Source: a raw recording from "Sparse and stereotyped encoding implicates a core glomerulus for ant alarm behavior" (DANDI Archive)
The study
The authors image odour-evoked calcium signals in the antennal lobe, the brain's first smell centre, of living clonal raider ants (Ooceraea biroi). They ask how alarm pheromones are represented across glomeruli and how alike this is between individuals; general odorants and a paraffin oil control were also given.

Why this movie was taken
It is one of many recordings, from the general odorant set. A 60-day-old worker (clonal line B; ie1-DsRed, ObirOrco-QF2, 15xQUAS-GCaMP6s) received 48% 3-hexanone from 2.3 to 7.3 s (caption; the archive gives a nominal 3 s start). GCaMP6s in olfactory sensory neuron axons brightens as calcium rises. Right antennal lobe; up is lateral, right is anterior, though the picture may be rotated or mirrored. Left: fluorescence, dim planes brightened. Right: rise over the first two volumes, black 0% or less to white +575%; falls are not shown, and tissue movement or depth drift can cause speckle, patches or bright edges. Two-photon maximum projection of 8 of 33 planes, 15 µm apart (35-140 µm deep), so depth is lost. Sideways shifts were corrected per plane; bleaching was not. 40 volumes, about 1.2 s apart, 0 to 47.18 s; 0.385 µm per pixel.

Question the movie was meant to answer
Does calcium in the antennal lobe change around the 3-hexanone stimulus and, if so, where, when and for how long?

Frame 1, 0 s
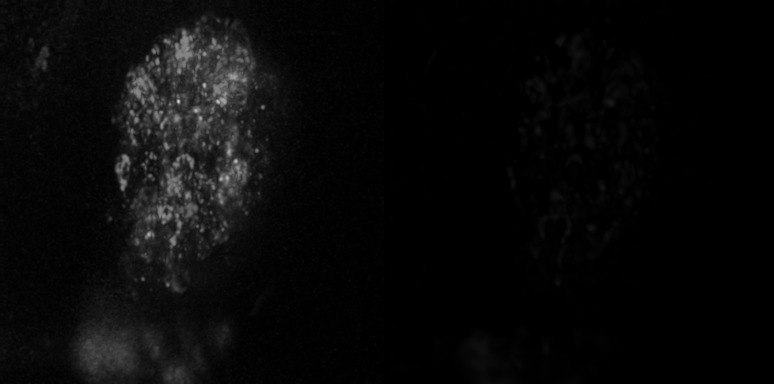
The right antennal lobe is at rest, about two seconds before the odour. Sensory neurons in the antenna send their axons here, where they end in glomeruli, compact knots of synapses with projection neurons and local interneurons. In insects generally, neurons expressing the same receptor converge on the same glomerulus, and clonal raider ants have roughly 500 glomeruli. Each odorant receptor works with the co-receptor Orco as a cation channel. Odour binding depolarises the neuron, spikes travel to its terminals, and calcium enters there to drive transmitter release. Because the Orco driver puts GCaMP6s in these neurons, the signal reports sensory input to the lobe rather than projection neuron output.

The axons already show resting fluorescence, as clusters and small rings packed through an oval lobe. The rings probably mark terminals around glomerular rims, although glomeruli from different depths overlap here. Resting brightness mixes sensor amount with baseline calcium, so brighter clusters need not be more active. The near-empty rise map is expected, since this volume helps define the baseline; its faint outlines fit noise or slight movement. The experiment will test which terminals 3-hexanone, a small ketone, recruits, and how long their calcium stays raised.

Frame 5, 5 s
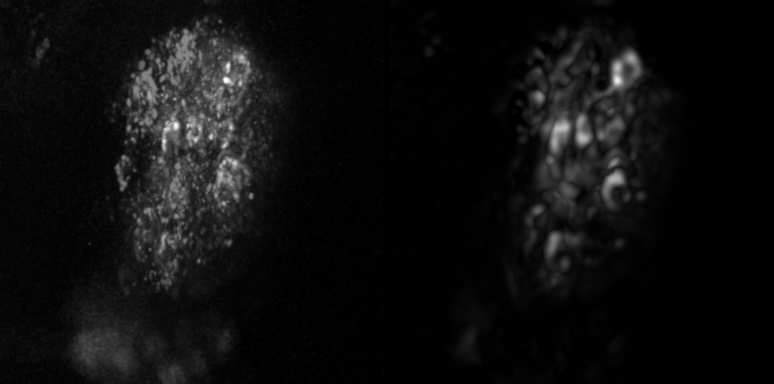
Sensory axon terminals in several glomeruli have probably taken up calcium in response to 3-hexanone, but the lobe moved in the same 1.2 s, so response and displacement arrive together. The GCaMP6s map rises strongly about 2.5 s after odour onset, having stayed near baseline at about 1.3 s. Odour delivery, spike conduction and the slow sensor could each contribute to that lag, but the movement means the lag itself is only approximate.

The strongest rises are glomerulus-sized: one at the anterolateral edge (if the stated orientation holds), two side by side in mid-lobe and a crescent along the anterior side, with a weaker one toward the medial end. Such separate patches fit a ketone activating several receptor types, each feeding its own glomerulus, although the number is uncertain in a projection.

The movement, probably in depth, involves the whole lobe: a round mid-lobe glomerulus seen just before has vanished, a ring at the posterior edge has reappeared, and the fine fluorescence pattern is almost completely replaced. Each rise is therefore measured partly against different tissue, so its size cannot be trusted. The weaker rise across much of the lobe is most suspect; in other work 48% 3-hexanone drove broad input in young clonal raider ants but far less in ants about 60 days old (PMC11265976). Persistence and later decay in steady tissue would strengthen the calcium reading.

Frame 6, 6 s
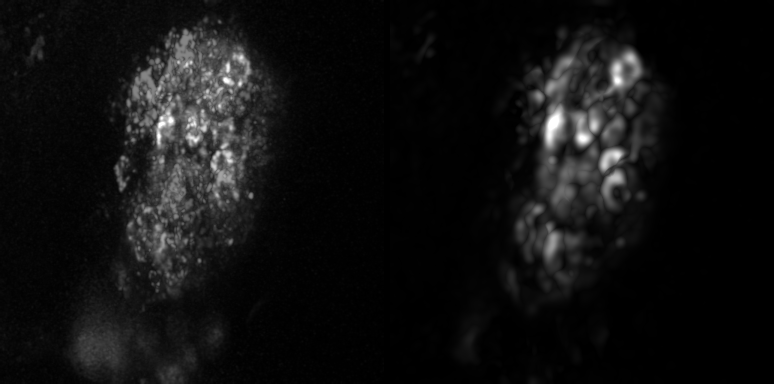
Sensory terminals are still gaining signal while 3-hexanone flows. The lobe's average rise climbs from about +85% to +123% in one volume, and its raw fluorescence also increases. The anterolateral glomerulus keeps its bright rim and dim core and brightens further, and the anterior crescent persists and gains slightly, which strengthens the calcium reading for both. Continued gain fits calcium entry still exceeding clearance, with GCaMP6s also filling slowly; strong adaptation is not evident.

The two mid-lobe patches rise more, the posterior one most. Weaker receptor activation could make these axons fill more slowly, but the patches also change shape and shift slightly, so part of the gain may be displacement. A second crescent appears just lateral to the anterior one, where a small ring has come into view in the fluorescence; this could be another recruited glomerulus or one brought in by depth drift. The fainter central rise also grows and broadens, perhaps weaker input to other glomeruli, but it is the least secure part of the response.

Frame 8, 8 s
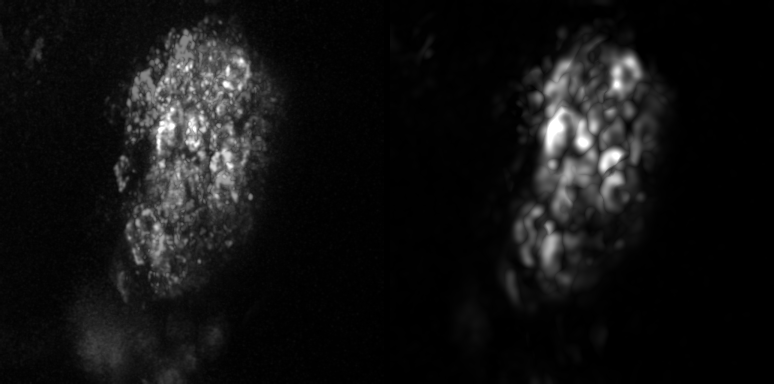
Sensory terminals go on gaining signal about 1.2 s after 3-hexanone ends, with no decline yet. Leftover odour in the air or antennal fluid, continuing receptor activity, slow calcium clearance and GCaMP6s's slow kinetics could each sustain the signal; one volume after offset cannot separate them.

The posterior mid-lobe patch brightens through both volumes and spreads into an arch toward its neighbour, which also gains, although its core has reached the top of the displayed range. The fainter central area just medial to them now brightens as well. Calcium probably kept building in those axons, although the new arch may partly be another glomerulus or tissue shifting into place. The anterolateral rim holds almost level, as though its input or the sensor has reached a plateau.

The second anterior crescent nearly vanishes near odour offset and then returns, as the ring beneath it loses and regains its outline. Depth movement explains this flicker better than calcium does, so my earlier suggestion of another recruited glomerulus there is weakened.

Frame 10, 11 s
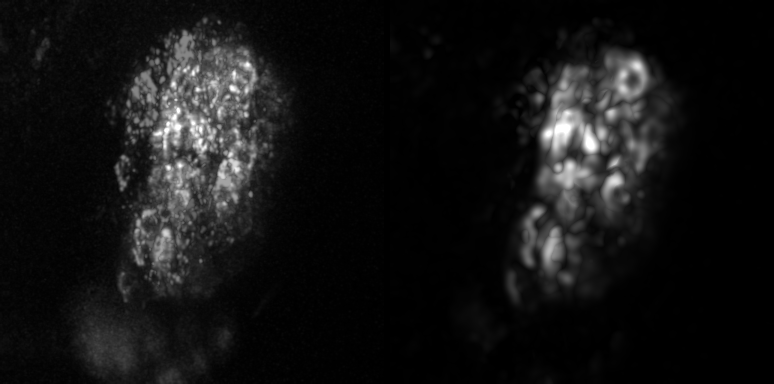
Sensory terminals reach their strongest mid-lobe signal about 2.4 s after 3-hexanone ends. The lobe at 9.7 s is back in nearly the arrangement it had at odour offset, yet the posterior and anterior mid-lobe patches and the fainter central area are all brighter than they were then. This comparison favours real calcium gain over displacement. Residual odour or receptor activity probably keeps calcium entering, or clearance is slow; GCaMP6s's slow kinetics could contribute to the delay.

The next volume cannot be read as the start of clearance. The posterior mid-lobe patch dims and splits and the anterolateral rim softens, but the fluorescence pattern shifts at the same moment, a medial oval glomerulus becomes clearer, and total lobe fluorescence does not fall. The anterolateral area keeps its raw brightness while its mapped rise drops, as expected if different tissue is now set against the same baseline. The bright core of the anterior mid-lobe patch and the original anterior crescent both persist.

The second anterior crescent collapses again to a sliver while its neighbour holds, which further favours movement over recruitment there.

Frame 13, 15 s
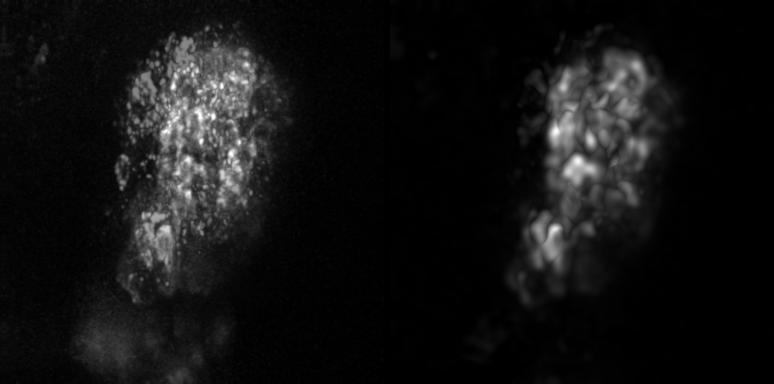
Sensory terminals still carry most of their signal about 7 s after 3-hexanone ended, and clearance cannot yet be separated from movement. The posterior mid-lobe patch fades and its anterior neighbour's bright core shrinks and dims, which could be calcium removal by pumps and exchangers as entry falls. But these losses coincide with tissue shifts: the mid-lobe fluorescence rearranges at 12 s and again between 13 and 15 s, when both patches drop together. Total lobe fluorescence stays almost level throughout, so there is no general emptying of calcium from the terminals.

The area just medial to them does not fade. It has condensed into a cross-shaped patch that is as strong as, or stronger than, it was at 11 s. Terminals may differ in how long their receptors keep signalling or how fast they clear calcium, and residual odour could outlast its effect on less sensitive receptors; tissue moving into place could also produce part of the contrast.

The original anterior crescent abruptly loses its ring shape by 12 s as the fluorescence beneath it rearranges, so its earlier persistence is weaker evidence for calcium than I suggested. The medial ovals also reshape with the tissue, making their brightness changes unreliable.

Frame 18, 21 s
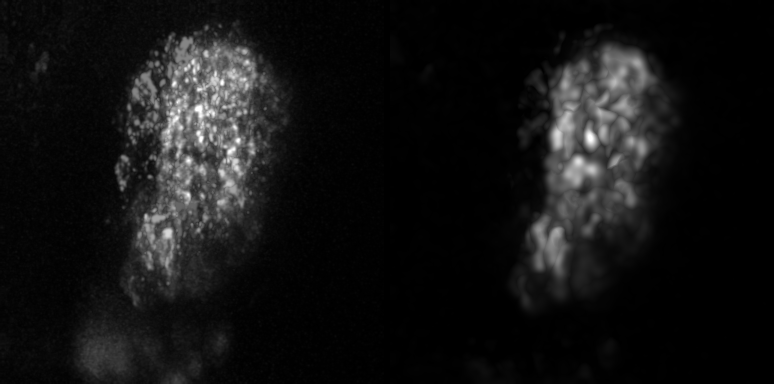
Sensory terminals show no overall decline up to almost 14 s after 3-hexanone ended. The lobe is now at its steadiest so far, and from 16 to 18 s the mid-lobe patches, the cross-shaped patch and the lobe's total fluorescence stay close to level. In steadier tissue than before, this plateau is better evidence that the signal outlasts the odour. Lingering odour or continued receptor activity could keep calcium entering these axons; slow sensor kinetics alone would not easily account for so long a tail. Bleaching has not visibly lowered the signal.

Small movements still intrude. The anterior neighbour's bright core dims at 18-19 s and then rebounds at 21 s, in step with a small sliver just anteromedial to it. The anterolateral rim likewise blurs into its surroundings and then brightens again at 21 s, while the cross-shaped patch dims slightly. This flicker, without a new stimulus, favours depth movement over renewed input.

The broad, sharp-edged mosaic across the lobe does not fade and even strengthens a little by 21 s. A lasting tissue offset from baseline could explain much of it, so persistence alone does not prove calcium.

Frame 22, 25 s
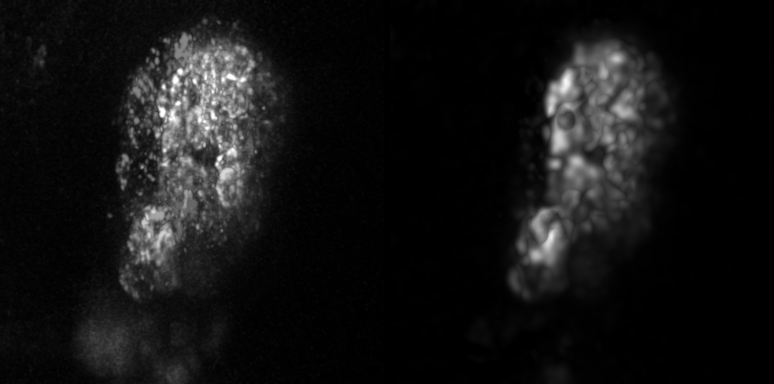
The antennal lobe moves abruptly between 24 and 25 s, probably in depth, so most of this change cannot be read as sensory calcium. Until then the terminals hold their pattern, apart from a brief shift at 23 s that largely reverses by 24 s. At 25 s an anterior ring-shaped glomerulus and a clearer medial oval come into view, a dark mid-lobe gap opens, and the anterior mid-lobe core and much of the sharp-edged mosaic disappear together. The gap may be the one between dorsal and ventral hemi-lobes that other workers use as a landmark in this ant (PMC11265976). The simultaneous change supports tissue offset as a major source of the mosaic.

The cross-shaped patch survives the jump, though dimmer, which is compatible with lingering calcium there almost 18 s after 3-hexanone ended. Its dimming could be clearance or displacement.

Bright patches along the posterior edge, around a round glomerulus that rises less, strengthen with the jump and without a new stimulus, so renewed receptor input is unlikely. Neither that round glomerulus nor the anterior ring is at baseline: both sit roughly 150% above it, close to the lobe's average. With the whole lobe offset, such a moderate rise cannot show whether their calcium has recovered.

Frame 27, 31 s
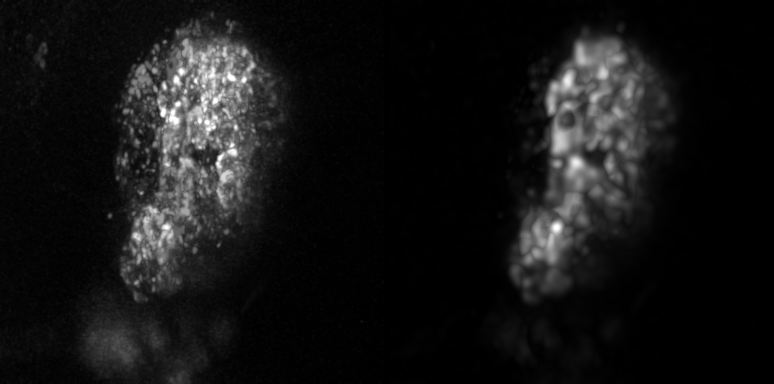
Sensory terminals show no clear new calcium response more than 20 s after 3-hexanone ended, and most of the lobe keeps its post-jump arrangement. From 27 to 31 s the lateral and mid-lobe tissue is nearly still, and the rise there neither grows nor decays. A calcium tail could be this flat only if input or clearance changed very slowly, while a lasting offset from the baseline position would look the same.

The exception is the medial end. By 30 s the medial oval breaks into smaller pieces and a compact bright spot appears there, matched by new fluorescence texture in that region alone. A local shift of the tissue explains this better than renewed receptor input. The anterior ring keeps its bright cap and rim.

The cross-shaped patch persists, but its core brightens between 25 and 28 s without a second stimulus. Drift probably contributes, so its dimming at 25 s is poor evidence of clearance. Its persistence still allows lingering calcium, but its level can no longer be trusted.

The patches flanking the round posterior glomerulus fade modestly by 31 s. Because they strengthened with the earlier jump, drift or bleaching could explain this as well as calcium clearance.

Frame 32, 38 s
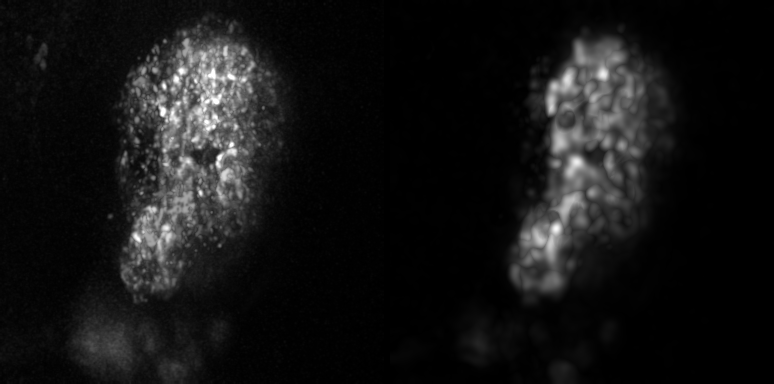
Sensory terminals show no clear new recruitment or steady clearance up to about 30 s after 3-hexanone ended; the lobe mostly shifts around one arrangement. The compact medial spot weakens by 34 s, returns at 35 s, fades into a streak at 36 s and returns again by 38 s. Renewed calcium entry is possible, but GCaMP6s and these terminals would have to switch quickly without an odour. Repeated changes in tissue shape, including in the diffuse tissue beyond the lobe's medial end, make movement in depth likelier. Gut or muscle contractions or haemolymph pumping could drive it, but that is a guess.

The cross-shaped patch dims around 34 s and recovers, so lingering calcium there remains possible but unproven. The patches beside the round posterior glomerulus also dim and recover, so the fading I noted by 31 s is weak evidence of clearance. That glomerulus still rises less than its neighbours but stays well above baseline, so it does not mark terminals that have recovered.

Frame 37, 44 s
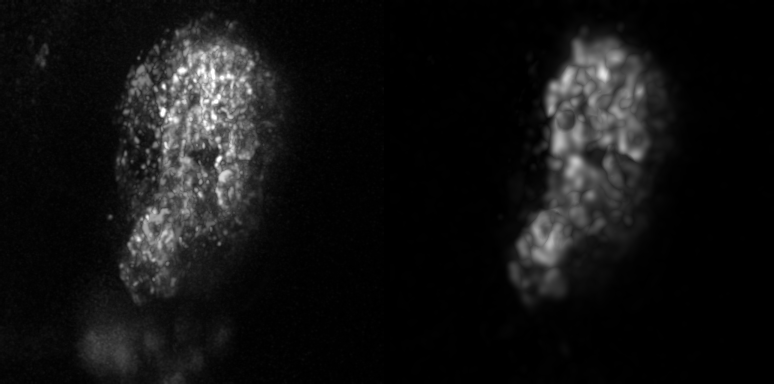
Sensory terminals give no clear new odour response up to about 36 s after 3-hexanone ended; the lobe instead shifts back and forth and then settles. Its arrangement at 38 s gives way to another at 39 s and largely returns at 40 s; from 41 s it takes up a third, which shares features with both and lasts to 44 s. A patch on the anterior flank, beside the dark mid-lobe gap, brightens at 39 s, dims at 40 s and brightens again from 41 s. Terminals switching calcium on and off together with tissue texture is unlikely, so reversible depth movement fits better, perhaps from the ant's own body movements.

The compact medial spot returns weakly at 40 s and is then lost as the medial lobe rearranges, which further favours displacement over calcium clearance. What seems to be the cross-shaped patch dips at 39 s but survives, so lingering calcium remains possible there.

The round posterior glomerulus still rises less than its neighbours. The bright edge just lateral to it has faded unevenly since 25 s, by about a quarter in the map and less in raw fluorescence. Slow calcium clearance could do this, but so could bleaching or continuing drift.

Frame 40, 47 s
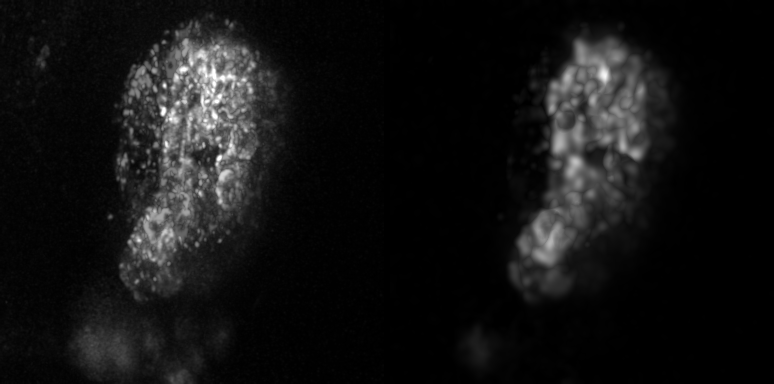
Sensory terminals show no clear new odour response as the recording ends, almost 40 s after 3-hexanone stopped. The lobe shifts again at 45-46 s: small spots along its posterior edge gain signal, spots on the anteromedial margin disappear, and the elongated patch beside the dark mid-lobe gap breaks up. By 47 s the posterior spots fade and parts of the 44 s pattern return. The diffuse tissue beyond the medial end also appears to rise, so movement in depth explains these changes better than receptor input.

What seems to be the cross-shaped patch and the neighbours of the round posterior glomerulus remain raised, but both are somewhat weaker than at 25-31 s, while the anterolateral area is not. Bleaching alone would hardly spare one region, so slow clearance in some terminals is possible; local drift could look the same.

Overall, the best evidence for sensory calcium is the rise in a few glomerulus-sized areas during the odour. It starts about 2.5 s after onset, inseparably from a large lobe movement, but keeps growing for another 5 s and is still there when the tissue steadies. Its true size and full duration and the number of glomeruli recruited remain unresolved.

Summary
Sensory neurons of the antenna carry odour information into glomeruli of the antennal lobe. Receptor-Orco channels depolarise these neurons, and calcium entering their terminals drives transmitter release; GCaMP6s reports that input. At 0 s the terminals were at rest. At about 5 s, some 2.5 s after 3-hexanone began, calcium probably rose in a few glomerulus-sized areas: an anterolateral ring, two mid-lobe patches and an anterior crescent. The whole lobe moved in the same volume, probably in depth, so onset and size are uncertain. Signal then kept growing through the odour, and the mid-lobe patches peaked near 10 s, about 2.4 s after it ended. They dimmed between 11 and 15 s, but together with further tissue shifts, while total lobe fluorescence stayed level. From 16 to 18 s the tissue was steady and the signal held. The lobe jumped again at 24-25 s and shifted repeatedly until 47 s. A broad rise stayed to the end; displaced tissue compared with its early baseline could produce much of it.

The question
The movie answers partly. Calcium very probably rises in sensory terminals after 3-hexanone. The best evidence within the movie is growth after the first jump: the lobe lies in nearly the same position at 7 and 10 s, yet the mid-lobe patches are brighter at 10 s. Support comes from another 3-hexanone recording of this ant with steadier tissue. There a ring in about the same anterolateral place rose during the odour and stayed raised, while two other patches peaked near 10 s and took roughly 15-25 s to halve. Only about a tenth of that lobe exceeded +100%, against about 60% here, and previous work found 48% 3-hexanone responses much reduced in ants of about 60 days (PMC11265976). The broad mosaic here is therefore probably largely displacement. The anterior crescents are less secure, since they changed with the tissue. The response lasts at least several seconds past offset, but its end is unresolved. One trial without a control cannot show odour specificity; an ethanol trial in this ant also gave patches, rising later and more slowly.

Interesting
1. Mid-lobe terminals gained signal after the odour ended, and the cross-shaped patch held while the posterior patch weakened. Receptor types may differ in deactivation, or residual odour may favour sensitive ones. The same ant's steadier recording also showed glomeruli decaying at different rates. Confidence is moderate for outlasting, low for the difference in this movie, where the tissue shifted. Shorter pulses, measured odour clearance and antennal recordings could test this.

2. The anterolateral glomerulus showed a bright rim around a dim core, and a similar ring appeared in the repeat recording. Sensory axons may end mainly in its outer layer, as in honeybee glomeruli, leaving the core to other neurons. Confidence is low to moderate, because depths overlap. Single-plane imaging with synaptic and projection neuron labels would test it.

3. The lobe moved most strongly just as the response appeared, and later shifted among several positions. The ant's muscles, gut or haemolymph pumping could drive this, and odour might trigger some of it; the repeat recording showed no such jump at onset. Confidence is high for movement, low for its cause. Filming the body and tracking DsRed or another calcium-independent marker, if visible in the lobe, across odour and paraffin oil trials would help.

